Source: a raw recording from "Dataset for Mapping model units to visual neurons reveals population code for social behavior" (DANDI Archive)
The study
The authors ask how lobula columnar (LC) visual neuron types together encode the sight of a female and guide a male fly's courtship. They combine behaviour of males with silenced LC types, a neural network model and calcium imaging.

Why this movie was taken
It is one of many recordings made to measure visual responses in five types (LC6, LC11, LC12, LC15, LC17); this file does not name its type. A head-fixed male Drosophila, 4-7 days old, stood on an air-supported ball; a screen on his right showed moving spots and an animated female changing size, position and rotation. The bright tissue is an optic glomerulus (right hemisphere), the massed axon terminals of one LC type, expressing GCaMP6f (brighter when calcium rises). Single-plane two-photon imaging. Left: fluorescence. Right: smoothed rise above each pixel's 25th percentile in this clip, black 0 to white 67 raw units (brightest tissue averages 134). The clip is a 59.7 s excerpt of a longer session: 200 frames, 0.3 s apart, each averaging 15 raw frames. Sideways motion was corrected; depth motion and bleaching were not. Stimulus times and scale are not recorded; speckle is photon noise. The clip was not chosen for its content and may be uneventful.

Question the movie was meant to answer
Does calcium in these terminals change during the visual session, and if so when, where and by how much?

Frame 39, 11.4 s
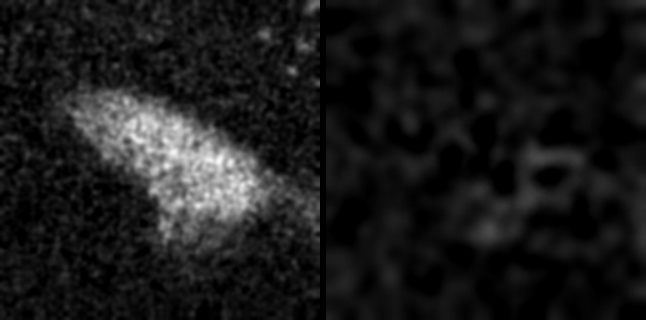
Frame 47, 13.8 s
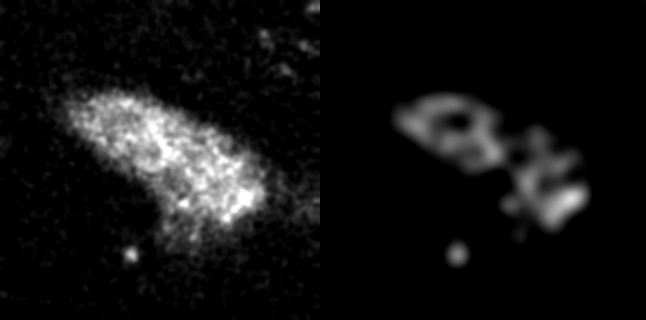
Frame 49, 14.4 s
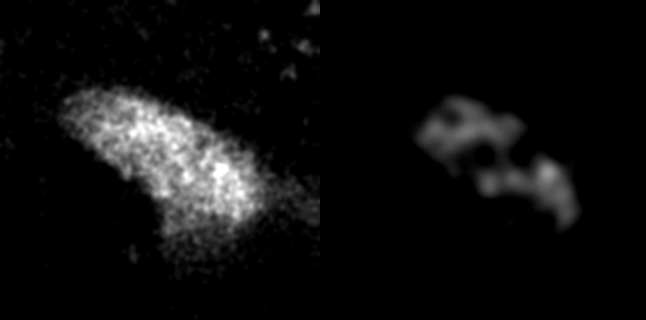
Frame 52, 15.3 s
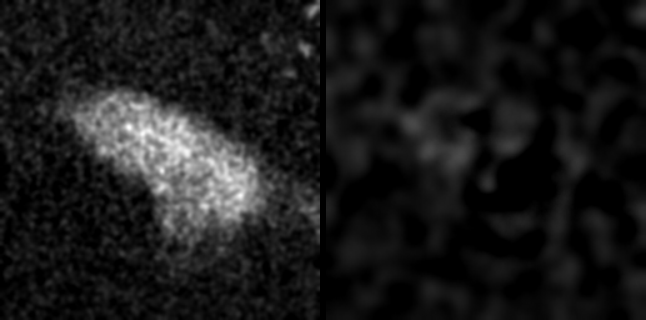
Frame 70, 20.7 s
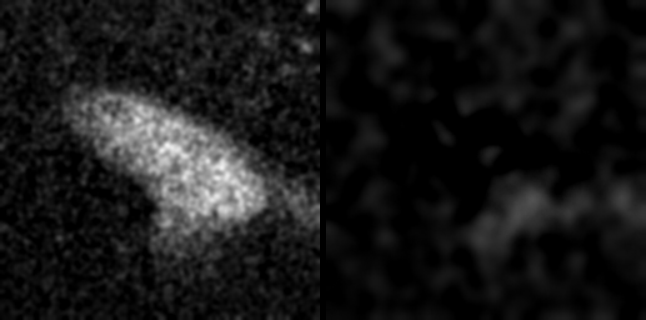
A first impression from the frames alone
The only shared calcium event follows the onset of field darkening, and the return of light evokes nothing: a possible OFF or dark-object response. Frames and notes: the surroundings darken from 12.9 s, both halves rise from 13.5 s, peak at 14.1 s and decay while the field is still dark. The abrupt return of light at 15.0 s brings no second rise. Inference: if the background light comes from the screen, the terminals were driven by a dark transition or a growing dark figure, not by sustained darkness or by brightening. The darkening leads the rise by about 0.6 s, so an electronic baseline droop caused by brighter tissue cannot have started it. In other work several LC types respond to dark looming or moving objects. Only one event was seen, and its stimulus is unknown.

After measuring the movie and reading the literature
One fly's visual terminals fire as screen darkens
In one recording, one brief calcium rise in a male fly's visual nerve endings began about 0.6 seconds into a two-second dimming that is probably the experiment's own growing black spot, but the stimulus is unlogged and most dimmings in the other recordings drew no such rise.

The test that would decide this, a match to the stimulus log across the session, cannot be run here. The test that could be run, other darkenings in other flies, did not give a rule: 2 of 7 carry a rise above z 4, neither secure, and 14 of 17 events in six movies come without darkening. The claim is therefore about one event in one movie.

That event is real. Background light falls from 12.9 s and returns at 15.0 s; the terminals begin to rise at 13.5 s and peak at 14.1 s. Most background pixels hit the display floor, so the ramp looks flatter than it is. Allowing for clipping, it falls nearly linearly by 24-28 units. Correcting for this, calcium peaks 36% above baseline in both halves and is back at baseline by 15.0 s. The image does not shift in plane. Nothing follows the return of light in this single trial. A second, shallower darkening at about 54 s, not mentioned by the first reader, gives at most a doubtful 8% in one frame.

What darkened is inferred. Dips in other movies without tissue brightening argue against a detector droop. Stray projector light is a known problem in such rigs. The Methods describe black spots that grow steadily on grey, and looms that fill the screen almost at once. The ramp fits gradual growth over about 2.0-2.5 s far better than a step or the fast looms. A steadily growing spot is the most likely stimulus, at about 0.6, but with a strain: the simplest flat-screen area law fits small slow spots better than the large ones that the depth suggests.

The interpretation is partly supported. A growing dark figure is plausible; a pure OFF response is neither shown nor excluded. Three results count against reading it as a general response: a similar gradual dip in movie 778 gave no rise, abrupt darkenings in 784 and 767 showed no clear one apart from an insecure one in 767, and the second dip here gave almost none. Unknown and probably different cell types, and different spot sizes, could explain this, but that is untested.

The biology is known. The nearest paper opened is the source itself, whose Fig. 2c caption reports LC15 responses to a linearly enlarging dark spot. LC6 responds to dark looming, to darkening and to edge motion but not to bright looming. What remains is a practical point for this clip: the probable stray light marks stimulus times, and its loss hides part of the calcium signal.

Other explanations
1. Response to darkening itself (OFF), without expansion. For: luminance falls throughout; LC6 responds to luminance-matched darkening (PMC7744102). Against: abrupt deep darkening gave no visible raw ROI rise in 784 or at 767's second dip, but background is fully clipped there, so a rise cannot be fully excluded, and types may differ. Not separable. ~0.15.
2. Another dark figure (fictive female, natural sequence, moving spot). For: the growth law is unresolved. Against: female sequences last 10 s in 30 s blocks; this dip is isolated, ~2 s and deep. ~0.15.
3. Spontaneous, movement-linked or other-stimulus event coinciding by chance. For: n=1; 14 of 17 events across movies are outside darkenings, so events need no darkening. Against: in this movie the only event above z 4 falls in the dark frames (9 of 200); the dark-frame mean exceeds all 199 circular shifts, though one event drives that. ~0.2.
4. Detector droop. Against: darkening leads by 0.6 s; dips elsewhere occur without tissue brightening. ~0.02.
5. Motion in or out of plane. Against: shifts <=0.4 px, shape unchanged, both halves up; depth motion is not measured directly. ~0.03.
Rivals overlap and do not sum to 1.

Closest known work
Nearest: PMC11136655 (opened, passages and Methods). Same dataset; LC15 responses to a linearly enlarging dark spot (Fig. 2c caption). Differs: repeat averages with known type and stimulus; here one unlabelled trial.
PMC7744102 (opened, passages): LC6 prefers dark looming, also responds to darkening alone and edge motion, not to bright loom or receding dark. Differs: components separated, type known.
PMC5293491 (opened, passages): LC16 and LC6, not LC11, respond to looming (Fig. 12 caption).
PMC9651947 (opened, passages): LC6, LC12 and LC17 among glomeruli responding to a dark loom; blue filter used to limit projector bleedthrough.
PMC7515906 (opened, passages): stimulus light in the detection band makes an imaging artefact.
PMC9041195 (not opened, search hit): stimulus and detection crosstalk.
Left as new: no new biology; only the use of leak as a stimulus clock in these files, and the size of its offset in this clip.

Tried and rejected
Raw background as darkening depth: rejected, clipped; censored fit used, checked by slope and intercept regression (the intercept is noisy, sd 4.2, and shallower than the censored fit, -11 against -18.6 relative to median at frame 48). Expansion rate: not identifiable. Second darkening as a repeat: not accepted. A general darkening rule across movies: not supported, 2 of 7 and insecure. Detector droop, in-plane motion, saturation: rejected.

Processing: averaging 15 frames limits timing to 0.3 s and could blur the lag. The contrast floor clips the background and makes a linear ramp look flattening. Constant background subtraction cannot make a time-varying dip; rigid shifts with mirrored edges cannot darken the field and brighten the glomerulus by a third. The right panel (25th percentile, 6 px smoothing) was not used. Single-plane imaging leaves depth motion unmeasured. The 60 s excerpt hides the base rate of events and darkenings.

